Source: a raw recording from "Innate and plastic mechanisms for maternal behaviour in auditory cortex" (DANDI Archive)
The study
Mouse pups away from the nest emit ultrasonic distress calls, and virgin females can come to retrieve them while co-housed with a mother and litter. The authors image calcium in excitatory or inhibitory neurons of female auditory cortex while playing tones, recorded pup calls or calls changed in tempo. They ask how much sensitivity to calls is innate and how experience and oxytocin shape it.

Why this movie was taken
It is one of many recordings made to compare pup-experienced and pup-naive females; it was not chosen for what it shows and may be uneventful. Mouse EV38 (C57BL/6) is an experienced, co-housed virgin; left auditory cortex, in vivo two-photon imaging. One grey panel shows a calcium indicator (type not recorded) in excitatory neurons; a cell brightens as calcium rises with firing. Prototypical calls (the most common interval between syllables) were played, but sound times are not stored. The clip is 232 frames over 59.14 s, about 0.26 s apart, from raw frames 527-760 of 1220. A 3-frame (0.8 s) running mean and slight smoothing blur fast changes. Contrast is fixed; motion and bleaching are uncorrected, so the picture may shift. Scale is not recorded; the view may be rotated or mirrored.

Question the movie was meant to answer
Do excitatory neurons in an experienced female's auditory cortex change in brightness while prototypical pup calls are played, and if so which ones and when?

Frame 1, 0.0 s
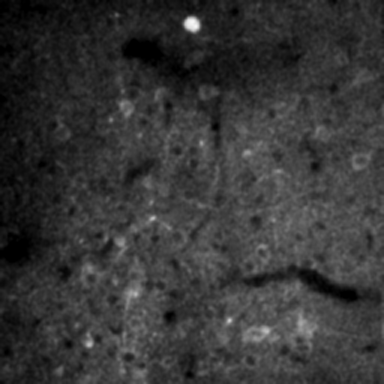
Excitatory neurons of the auditory cortex sit here in a mesh of their own dendrites and axons, most of them near resting calcium. Several somata appear as faint rings, because the indicator fills the cytoplasm but seems largely excluded from the nucleus; the diffuse glow between them is neuropil, with a few thin processes and bright spots that are probably dendrites or axons. Blood carries no indicator, so vessels stand out as dark branches, including a long one below the centre, while small dark discs are probably unlabelled cells or capillaries cut across.

When sound-driven input from thalamus and other cortical cells makes a neuron spike, voltage-gated channels admit calcium, which binds the indicator; brightness rises quickly and decays more slowly as calcium is cleared. In other work, responses to pup calls in the left auditory cortex of virgins grew during co-housing, a plasticity linked to oxytocin (PMC8387235). The recording tests which cells in this co-housed female respond to prototypical calls.

One very bright soma near the large dark vessel shows no dark nucleus. It may be carrying a large calcium load, with glare from the cytoplasm hiding the nucleus, or it may hold excess indicator or be unhealthy. A single frame cannot separate activity from expression level, so this serves as a baseline.

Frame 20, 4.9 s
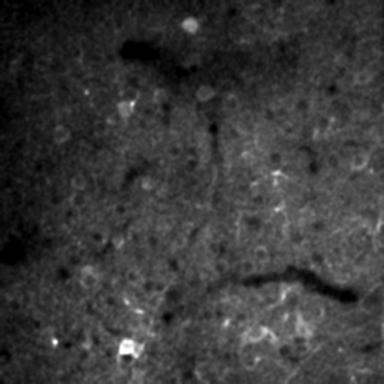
One excitatory neuron near the lower edge of the field has gone from blending into the neuropil to being the brightest cell in it. Its soma first rises at about 1.5 s, dims only partly, then jumps between 4.1 and 4.9 s, which suggests a second, stronger bout of spiking that added calcium before the first load was cleared.

At 4.9 s thin processes also light up across the right half and below the long vessel, probably dendrites or axons of active cells. Other processes brightened earlier and faded within seconds, so different cells take turns. Many ring-shaped somata barely change, arguing against a whole-field shift in focus and for sparse activity. The late, widespread rise could reflect a shared input, such as a call, or spontaneous activity; without sound times these cannot be separated.

The evenly filled soma loses about 40% of its brightness in a smooth decay while vessels and rings hold still. This is best explained by a neuron clearing a large calcium load from a bout that ended at or before the start of the clip, so the cell is probably functional rather than permanently overfilled.

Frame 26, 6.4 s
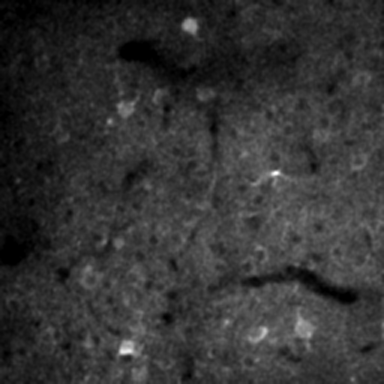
The shared burst is ending as neurons clear calcium, but one cell's processes peak late. Several thin branches meeting at a compact hub above the long vessel brighten together from 4.9 s to about 5.4 s, then fade. This is probably one neuron's dendritic tree cut by the imaging plane, loaded by spikes spreading back into the branches or by a local dendritic calcium spike. By 6.4 s the hub outlasts its thin branches, as expected if fine processes, with more membrane per volume, clear calcium faster (dendrite diameter is known to affect both the peak and the decay of calcium: PMC4107854). A second process at the field's edge rises and falls at nearly the same time, suggesting common drive, though sound remains unproven.

The lower-edge neuron dims throughout without another jump, fitting slow decay after its bout. Below the vessel, fine processes fade while a triangular, probably pyramidal soma stands out more clearly. The tissue moves very little here, so most of these changes are probably calcium. The evenly filled soma has nearly levelled off, as a neuron should once most of its load has been cleared and it approaches its own resting brightness.

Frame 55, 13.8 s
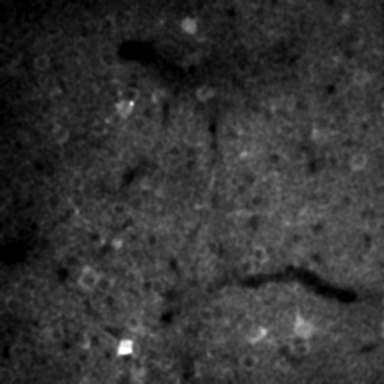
The lower-edge excitatory neuron fires a third and apparently larger bout: its soma jumps between 6.4 and 7.7 s and stays at or near the display's ceiling until about 13 s, then begins to dim. Its previous load had dimmed markedly within about 1.5 s, so this plateau suggests either continued spiking or a much larger calcium load; clipping hides which.

Other activity is brief and local. A compact body beside the upper-left triangular soma, probably a small soma profile or a thick dendrite, loads calcium abruptly at 6.7 s, peaks at 7.2 s and clears over the next two to three seconds. The dendritic hub is nearly dark by 7.7 s and flickers up weakly near 8.3 s, as a small wave begins: two bright beads above the active soma, the cap of a ring-shaped cell and several spots above the long vessel rise from about 8.2 s, peak near 8.7 s and have nearly all faded by 10.2 s. These are probably dendrites or axons clearing small calcium loads quickly; their coincidence hints at shared input, but a call cannot be confirmed. The field then quietens, apart from a bright spot from 13.3 s on the edge of the triangular soma, perhaps a dendrite. Most somata remain near baseline, so somatic firing is still sparse.

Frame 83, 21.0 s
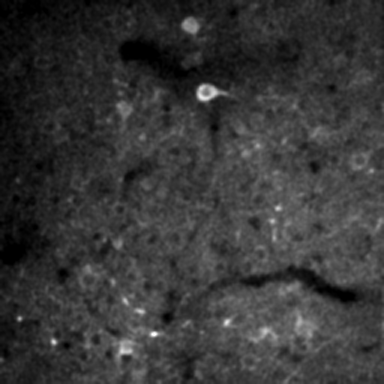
A previously quiet excitatory neuron beside the upper vessel fires strongly: its soma is still a dim ring at 20.5 s and among the brightest cells at 21.0 s. Its cytoplasm and a tapering process, probably a proximal dendrite, brighten while the nucleus stays darker, as expected for calcium rising in a healthy cell. Scattered spots and short processes brighten at the same time above the long vessel and near the lower-edge neuron, consistent with a shared input, possibly a call. Slightly earlier, from about 20.0 to 20.7 s, the evenly filled soma and a ring-shaped neighbour just below it brighten while the tissue is still, so activity near the large vessel leads the upper neuron's burst.

The lower-edge neuron fades through 16.1 s, fires a fourth bout by 17.4 s and is much dimmer by 18.7 s. That fast recovery makes continued or repeated spiking likelier for its earlier plateau than slow clearance alone. At 21.0 s it brightens again, modestly, with its outline unchanged, so it may join the new wave weakly. A long process in the lower corner brightens from 19.2 to 19.7 s and has faded by about 20.2 s, so activity still shifts between cells.

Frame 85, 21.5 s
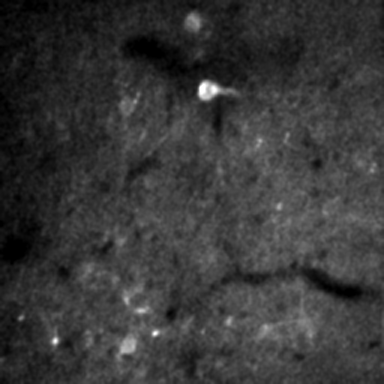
The cortex itself moves here, so most of this half-second's change is a different slice through the same cells rather than new firing. The somata and vessels shift together, ring-shaped cells and small dark discs blur out across the field, and the dark vessel spot beneath the active upper neuron becomes a streak, all of which fit tissue moving sideways and in depth. The mouse probably moved, though that is not recorded.

The upper neuron still holds a high calcium load: its soma and dendrite stay bright, and brightness rises further by 21.2 s, while the ring and nucleus are still visible and the tissue has barely moved. Continued spiking or lagging indicator could explain that rise. By 21.5 s its nucleus is largely hidden. The lower-edge neuron changes from a partial cap to a filled soma, so the new plane probably cuts more of its cytoplasm; because it was already brightening before the shift, a small calcium rise may be mixed in, but the two cannot be separated. Fading and newly visible thin processes are equally ambiguous.

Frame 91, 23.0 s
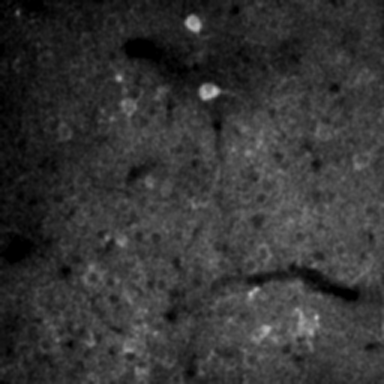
The cortex reaches its largest displacement near 22.0 s and then settles back towards its earlier plane, while the upper neuron starts to recover from its burst. Ring-shaped somata and small dark discs return gradually from about 22.3 s, and the vessel streak beneath that neuron tightens back to a spot, so the displacement was largely reversible.

The upper neuron's soma dims steadily and its dark nucleus reappears, while its dendrite, long at 22.0 s, is only a faint stub by 23.0 s. Faster calcium clearance from the thin process fits, but the dendrite may also be leaving the plane.

Below the long vessel, a cluster of processes and a spot near the vessel wall brighten from about 22.5 s, when most of the refocusing is over. This is probably new dendritic or axonal calcium. The evenly filled soma also ends clearly brighter than it was in the still tissue at 19.5 s, so calcium is probably part of its rise, along with refocusing. The lower-edge neuron returns to a dim, partial profile, so any calcium it took up during the movement was small and brief.

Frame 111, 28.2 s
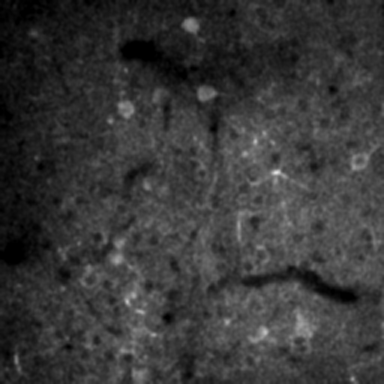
After a second tissue movement and a quieter spell, excitatory neurons load calcium again in a brief wave that moves between groups of processes. From 26.9 to 27.7 s a cluster of fine processes near the lower-left ring-shaped cells lights up together with a long, thin process mid-field. By 28.2 s that process is gone and the cluster is fading, while a branching hub above the long vessel brightens. The hub resembles the one active near 5 s, so probably the same dendritic tree is recruited again. A ring-shaped neuron near the right edge also brightens along with its dendrite, its nucleus still dark, suggesting modest spiking. A shared input such as a call could start this wave, but so could spontaneous activity.

The upper neuron keeps clearing calcium, apart from a small rebound near 26.4 s as the plane returns, and the lower-edge neuron stays quiet. The tissue moves again, most strongly at 24.1 s, and is close to its earlier position by about 26 s. The evenly filled soma peaks at 23.6 s, just before the largest displacement, then dims. One soma beside a small mid-field vessel becomes a brighter ring from 24.6 s, peaks near 25.1 s and fades over about a second; the plane is still displaced then, so depth may contribute.

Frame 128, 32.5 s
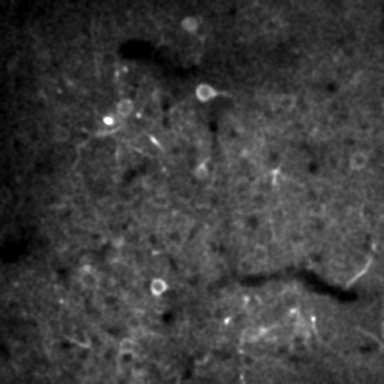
Two bouts of calcium entry occur here, separated by a quieter spell. The hub above the long vessel first peaks at about 28.8 s, its branches loaded along their length; most thin branches fade by 30.2 s, while the hub dims more slowly until about 31.5 s and then brightens a little again with the second bout. This repeats the pattern near 6 s, supporting recruitment of the same dendritic tree and faster clearance from thin processes.

The second, broader bout starts small at 31.7 s, in the compact body beside the upper-left soma, which also fired near 7 s, and in a few processes. A previously inconspicuous neuron left of the long vessel becomes a bright ring from 32.3 s, and by 32.5 s the compact body is near the ceiling and the upper neuron has fired again with its dendrite lit. Thin processes spread from the compact body, as expected if it is a cell or a thick dendrite with its own branches. These cells load calcium within about half a second of one another, perhaps from shared input such as a call, though the averaging blurs the exact order. The tissue hardly moves, so focus does not explain the jumps. The lower-edge neuron shows no clear bout, so different cells join different waves.

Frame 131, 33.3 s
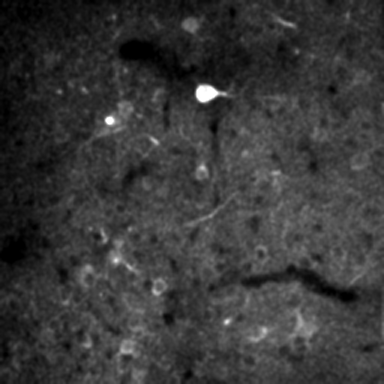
The upper neuron is now in its strongest bout so far, while its partner from the last wave is already recovering. Its soma climbs at every step from a bright ring at 32.5 s to the display's ceiling at 33.3 s, and the base of its dendrite brightens too. That points to a sustained burst of spikes adding calcium faster than the cell clears it. The nucleus disappears last, probably through clipping and glare from the cytoplasm. The ring-shaped neuron left of the long vessel peaks at 32.8 s and then falls quickly, so the two cells started almost together but differ in the length or strength of firing.

The tissue shifts very little here compared with the movements near 22 and 24 s. The long mid-field process and the lower-left cluster that emerge from 32.8 s, and the processes fading near the long vessel, are therefore more likely calcium than depth. That mid-field process and that cluster were also lit together near 27 s, so the same fibres are probably recruited again. Whether a call drove any of this remains unknown.

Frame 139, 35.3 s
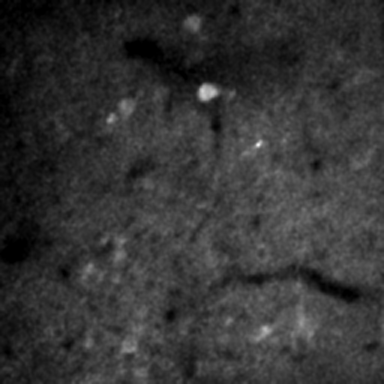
The wave ends as several neurons clear calcium, and a new tissue movement then begins to hide how far they recover. The long mid-field process and a short bright segment nearer the upper vessel fade together between 33.3 and 34.1 s, while ring-shaped somata and the evenly filled soma stay sharp. That favours calcium activity over depth as the source of their earlier brightness. The ring-shaped neuron left of the long vessel also sinks into the neuropil by about 34.3 s.

The upper neuron recovers later: its soma stays near the ceiling until about 34.6 s, then dims, fitting a stronger or longer burst. Its dendrite fades first, again consistent with faster clearance.

A compact spot right of that neuron's vessel appears at 34.8 s and peaks at 35.1 s. It rises while the tissue is still steady, so it is probably a newly active dendrite or axon. From 35.1 s the plane begins to shift, blurring ring-shaped cells, so the upper neuron's late fall may be partly focal.

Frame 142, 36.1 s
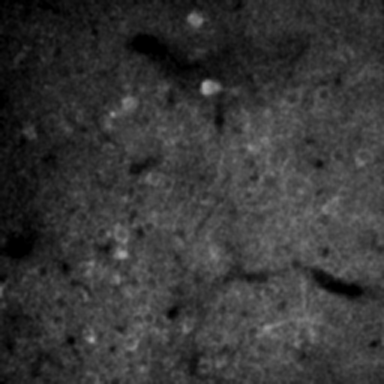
The cortex moves further from its earlier plane and reaches its largest displacement at about 36.1 s, so most brightness changes here do not show firing. Vessels and somata drift together and the middle of the long vessel thins, as they did near 22 and 24 s, and cells that were out of focus come into view. One lower-left neuron changes from a blur into a clear ring around its dark nucleus, better explained by this new depth than by new calcium.

The compact spot right of the small upper vessel fades steadily and is nearly gone by 36.1 s. Because it had brightened before the tissue moved, its fall probably combines calcium clearance in a thin process with loss of the plane. Below the long vessel, a short bright segment and a diffuse cluster become long, thin branches, probably dendrites now cut along their length.

The bright soma above the small vessel dims while others sharpen. Calcium clearance after its burst probably contributes, but depth also matters.

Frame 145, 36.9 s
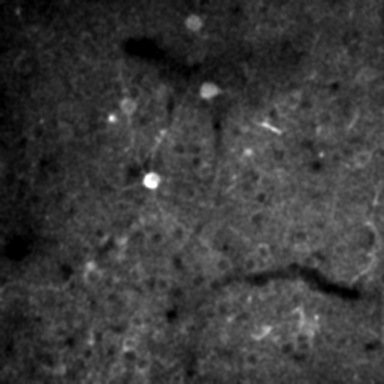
An excitatory neuron beside the small mid-field vessel now fires strongly, probably the same cell that brightened briefly near 25 s. Its soma goes from a faint outline at 36.1 s to a clear ring at 36.4 s, then nearly reaches the display's ceiling by 36.9 s. The ring shows calcium rising in the cytoplasm around a dark nucleus before glare nearly hides it. The 0.8 s averaging could stretch a sudden burst into this climb. By 36.9 s thin processes radiate from the soma, including a beaded one running upward, probably dendrites loaded by back-propagating spikes.

A spot beside the upper-left soma and a short segment right of the upper vessel brighten on the same schedule, suggesting shared input, though a call remains unproven. The tissue is returning from its displacement meanwhile: the long vessel becomes more continuous, small dark discs appear and the lower-left rings of the other plane fade. Depth could therefore explain the long process near the right edge, but hardly the soma's large rise. The two somata near the large upper vessel stay almost unchanged and do not join this bout. The burst follows the movement closely, so arousal linked to movement is another possible drive.

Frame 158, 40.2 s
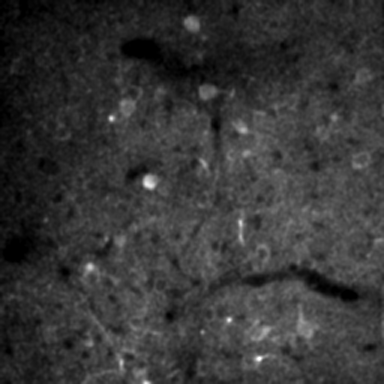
The mid-field neuron finishes its burst and slowly clears calcium, while firing passes to other cells. Its dendrites are lit in several directions at 37.4 s but nearly gone by 37.9 s, whereas its soma stays near the ceiling until about 39.2 s and is clearly dimmer by 40.2 s. Slower clearance from the larger soma fits, although continued spiking could prolong the plateau.

A compact body touching the lower-left ring-shaped cell joins late, jumping to the ceiling at 37.4 s and fading to a small spot by 40.2 s. It is probably a neighbouring soma or a thick dendrite. The long right-edge process also peaks at 37.4 s and is gone by 38.4 s, which makes calcium activity likelier than my depth explanation.

From 39.2 to 40.2 s, a tapered body right of the upper vessel and processes below the long vessel brighten in a smaller wave. Ring-shaped cells emerge too, so focus probably contributes; a call remains unproven.

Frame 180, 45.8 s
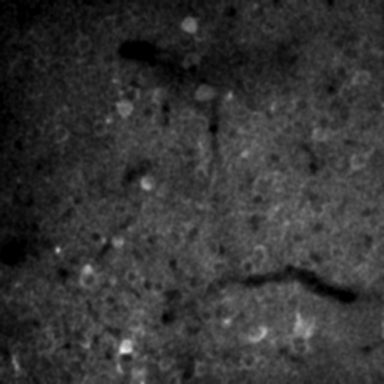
An excitatory neuron near the lower edge, probably the one that fired the early bouts, bursts again after more than twenty quiet seconds. Its soma jumps from the neuropil level at 42.0 s to near the display's ceiling at 43.0 s, stays there at 44.0 s, then dims through 45.8 s as calcium is cleared. Neighbouring rings and vessels change little by comparison, so focus hardly explains a rise this large.

The earlier wave is over: the short process above the long vessel is gone by about 41.5 s and the bright spot below the vessel by 43.0 s, while the mid-field soma dims until about 43.5 s. Thin processes above the long vessel, in the region of the branching hub, rise from 42.0 s together with the lower-edge soma and again near 44.0 s, perhaps sharing input with the bursting cell.

From 44.8 to 45.1 s the body touching the lower-left ring-shaped cell and the mid-field soma brighten modestly, together with spots near the small upper vessel, suggesting a second, weaker wave. No call can be assigned to either.

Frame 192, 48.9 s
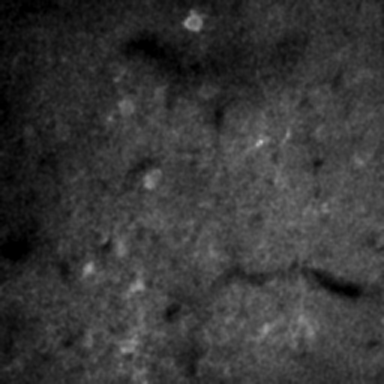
A brief wave of calcium passes through fine processes, then tissue movement interrupts the view. A thin segment right of the upper vessel and a short mid-field one light up at 46.9 s. By 47.4 s they are fading as more segments appear toward the right, with spots beside a small vessel there and below the lower-edge neuron. Most have faded by 48.4 s while rings and vessels hold still, so these are probably dendritic or axonal transients, with rapid clearance. Their staggered timing fits activity spreading among cells, though a call remains unproven.

The body touching the lower-left ring-shaped cell follows, dimming until 47.4 s and then brightening strongly by 47.9 s, probably a new burst. The mid-field soma rises modestly alongside it, while the lower-edge neuron continues clearing its load.

At 48.9 s vessels shift and small dark discs blur, so the plane has changed. The angular, brighter-rimmed soma above the large vessel and the bright segments right of the upper vessel could reflect depth as much as firing.

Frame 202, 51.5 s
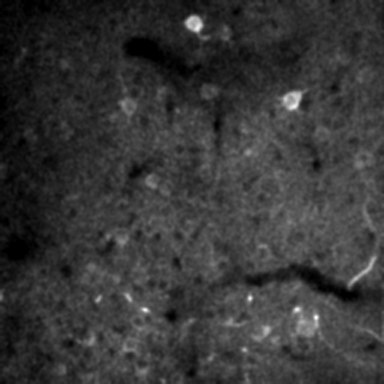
The cortex settles after its movement, then excitatory neurons and processes in several places load calcium almost together. From 49.4 to 50.2 s rings and dark discs return, so the plane is recovering. The bright segments right of the upper vessel blur and fade meanwhile, supporting depth as part of their earlier brightness. A compact body left of the large vessel appears at about 49.2 s, peaks near 49.7 s and is nearly gone by 50.7 s; it could be a brief transient or a cell crossing the plane. The mid-field soma dims, probably clearing calcium.

The evenly filled soma above the large vessel starts the next wave: it brightens by about half between 50.7 and 51.5 s and becomes a ring with a darker nucleus, so this neuron is firing rather than merely overfilled with indicator. By 51.5 s a neuron far right of the small upper vessel, inconspicuous at 50.9 s, is a bright ring with short lit processes and a darker nucleus, fitting a strong spike burst. A small profile beside the filled soma, a long process beside the long vessel and scattered spots below it brighten nearly together. Vessels and rings hold fairly still, so focus hardly explains this. Shared input is likely, perhaps a call, but spontaneous synchrony remains possible.

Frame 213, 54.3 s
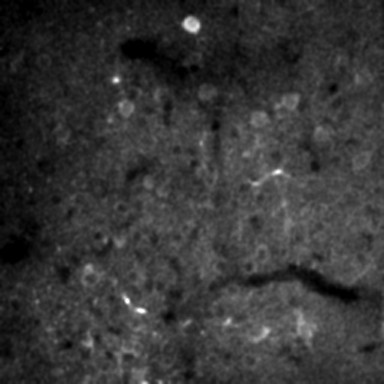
The neuron far right of the small upper vessel finishes its burst, an adjoining excitatory neuron peaks just after it, and the bright soma above the large vessel fires its strongest bout since the start of the clip. The right-hand soma peaks near the display's ceiling at 52.0 s; a second bright ring touching it peaks at about 52.7 s, when both show darker nuclei. The tissue drifts only slightly, so part of that delay is probably real. The pair then dims together and is faint by 54.3 s, fitting calcium clearance.

The soma above the large vessel clears its first load by about 52.7 s, then jumps between 53.0 and 53.8 s with its nucleus still darker than its cytoplasm, and is decaying by 54.3 s. Repeated loading and clearing mark it as an active neuron with high resting brightness.

Below the long vessel, most bright spots are gone by 53.3 s, and the long process beside it by 53.8 s. New activity then starts elsewhere: a process through the hub region rises from 53.8 s and is bright at 54.3 s, a compact spot above the upper-left soma appears from 54.0 s, and paired lower-left spots return, brighter than before. Vessels shift slightly at 54.3 s, so depth may contribute, as with the faint soma newly visible beside the fading pair. A call remains unproven.

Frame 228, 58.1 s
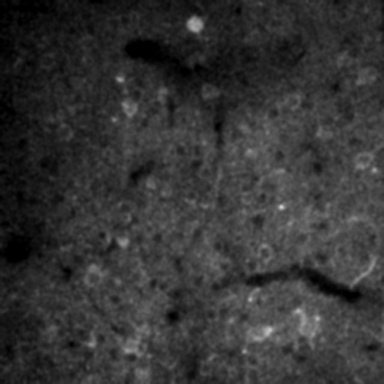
A local wave of calcium entry peaks below the long vessel, then clears. An excitatory neuron there becomes a bright ring by 54.8 s, and a compact body touching it nears the display's ceiling by 55.0 s and peaks at about 55.3 s, probably a second soma or thick dendrite firing slightly later. Thin processes around the nearby triangular soma brighten too, then largely fade by 56.3 s, while the ring-shaped soma dims more slowly, consistent with faster clearance from fine processes.

Beaded processes at the far left and the spot near the upper-left soma also peak around 55.3 s, as the process in the right half and the paired lower-left spots fade. That partial overlap could reflect shared input, but a call remains unproven. Vessels hold fairly still through the peak, favouring calcium over focus.

The soma above the large vessel clears its load from 54.3 s, falling smoothly with a time constant near 2 s and levelling off by about 57 s, while the tissue is steady, so this is calcium clearance rather than a loss of focus. From about 57.6 s the tissue slides sideways, so by 58.1 s the newly visible process at the long vessel's right end and the sharper ring near the right edge may reflect depth.

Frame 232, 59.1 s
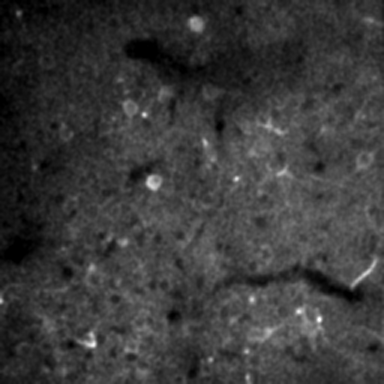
The clip ends as a new wave of calcium entry builds. An excitatory neuron beside the small mid-field vessel, probably the one that burst near 36.9 s, fires again: its soma climbs at every step from a faint outline at 58.1 s to a bright ring at 59.1 s, its centre still darker. Two branching processes to its right, spots near the small upper vessel and a forked process at lower left rise alongside it, probably dendrites or axons sharing input.

The process at the long vessel's right end keeps brightening too, making calcium likelier than the depth effect I suggested. The plane still shifts slightly, since rings above the long vessel fade, so some fine processes may only be coming into view; the soma's jump is harder to explain that way.

Below the vessel, the compact body keeps clearing calcium. Across the clip, different excitatory neurons fire in sparse, recurring bouts, but without sound times none can be assigned to a call.

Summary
Excitatory neurons of this auditory cortex load calcium when they spike and clear it over about one to several seconds, so the indicator brightens quickly and dims more slowly. Activity is sparse and changes hands. A lower-edge neuron fires repeated bouts from 1.5 s, holds near the display's ceiling from 7.7 to about 13 s, fires again by 17.4 s, and probably returns at 42.5 s. A neuron by the upper vessel bursts at 21.0 s and, more strongly, at 32.5–34.6 s. A mid-field neuron bursts at 36.4–39.4 s and probably again at 59.1 s. The very bright soma above the large vessel, which first looked overfilled, also fires: it clears a load from 0.0 s and loads again at 51.5 s and 53.8 s. A right-hand pair peaks at 52.0 and 52.7 s, and cells below the long vessel near 55 s.

Short waves in dendrites or axons accompany many bouts, and thin processes usually fade before somata, as expected from their faster clearance. Many ring-shaped cells barely change. Tissue movement, largest at about 22.0, 24.1, 36.1 and 49.3 s, swaps planes and mimics some activity; a sideways slide begins near 57.6 s.

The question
The movie answers this partly. Individual excitatory neurons clearly change: the upper neuron goes from a dim ring at 0.0 s to a very bright soma with a lit dendrite at 21.5 s, is bright again from 32.5 to 35.3 s, and is dim at 45.8 and 59.1 s. The lower-edge neuron, the mid-field neuron and the bright soma above the large vessel each rise and fall more than once while the tissue is fairly still.

Whether pup calls drive any of this is not answered, because sound times are missing. Near-simultaneous rises at 4.9, 32.5, 51.5 and 59.1 s suggest shared input, but they come at irregular intervals, and spontaneous activity or arousal could produce them. One experienced animal also cannot show an effect of experience.

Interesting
1. A branching hub above the long vessel lights up fully near 5.4 s and 28.8 s, and along part of its length near 54.5 s, with no soma identified. It may be one dendritic tree recruited repeatedly, by back-propagating spikes or local dendritic calcium spikes. Confidence is moderate that it is the same tree, low on mechanism. Fast volumetric imaging of tree and soma would separate these.

2. The mid-field neuron brightens just after the movements near 24 and 36 s and again after the slide near 57.6 s, but not clearly after those at 22.0 or 49.3 s. Arousal could drive it, or a sound could trigger both: in other work small body twitches occur spontaneously and are also evoked by sounds, with different effects on auditory cortex (PMC13326863). The rise near 25 s may be partly a depth effect. The upper neuron does not fit this pattern, since both its bursts begin before the tissue moves. Confidence is low. Motion-corrected imaging with pupil, body and sound records would test this.

3. Neurons differ in how fast their signal decays: the soma above the large vessel falls with a time constant of about 2–3 s, the larger of the right-hand pair about 1.4 s, and the ring-shaped neuron left of the long vessel about 0.6 s, close to the limit set by the averaging. Bleaching is an unlikely cause, since the neuropil keeps its brightness. The slow cell also has the highest resting brightness, so more indicator may be buffering calcium and slowing its clearance, or it may simply stop firing more gradually. Confidence is moderate that the rates differ, low on the reason. Recording spikes from these cells, with a calcium-independent measure of indicator level, would help.

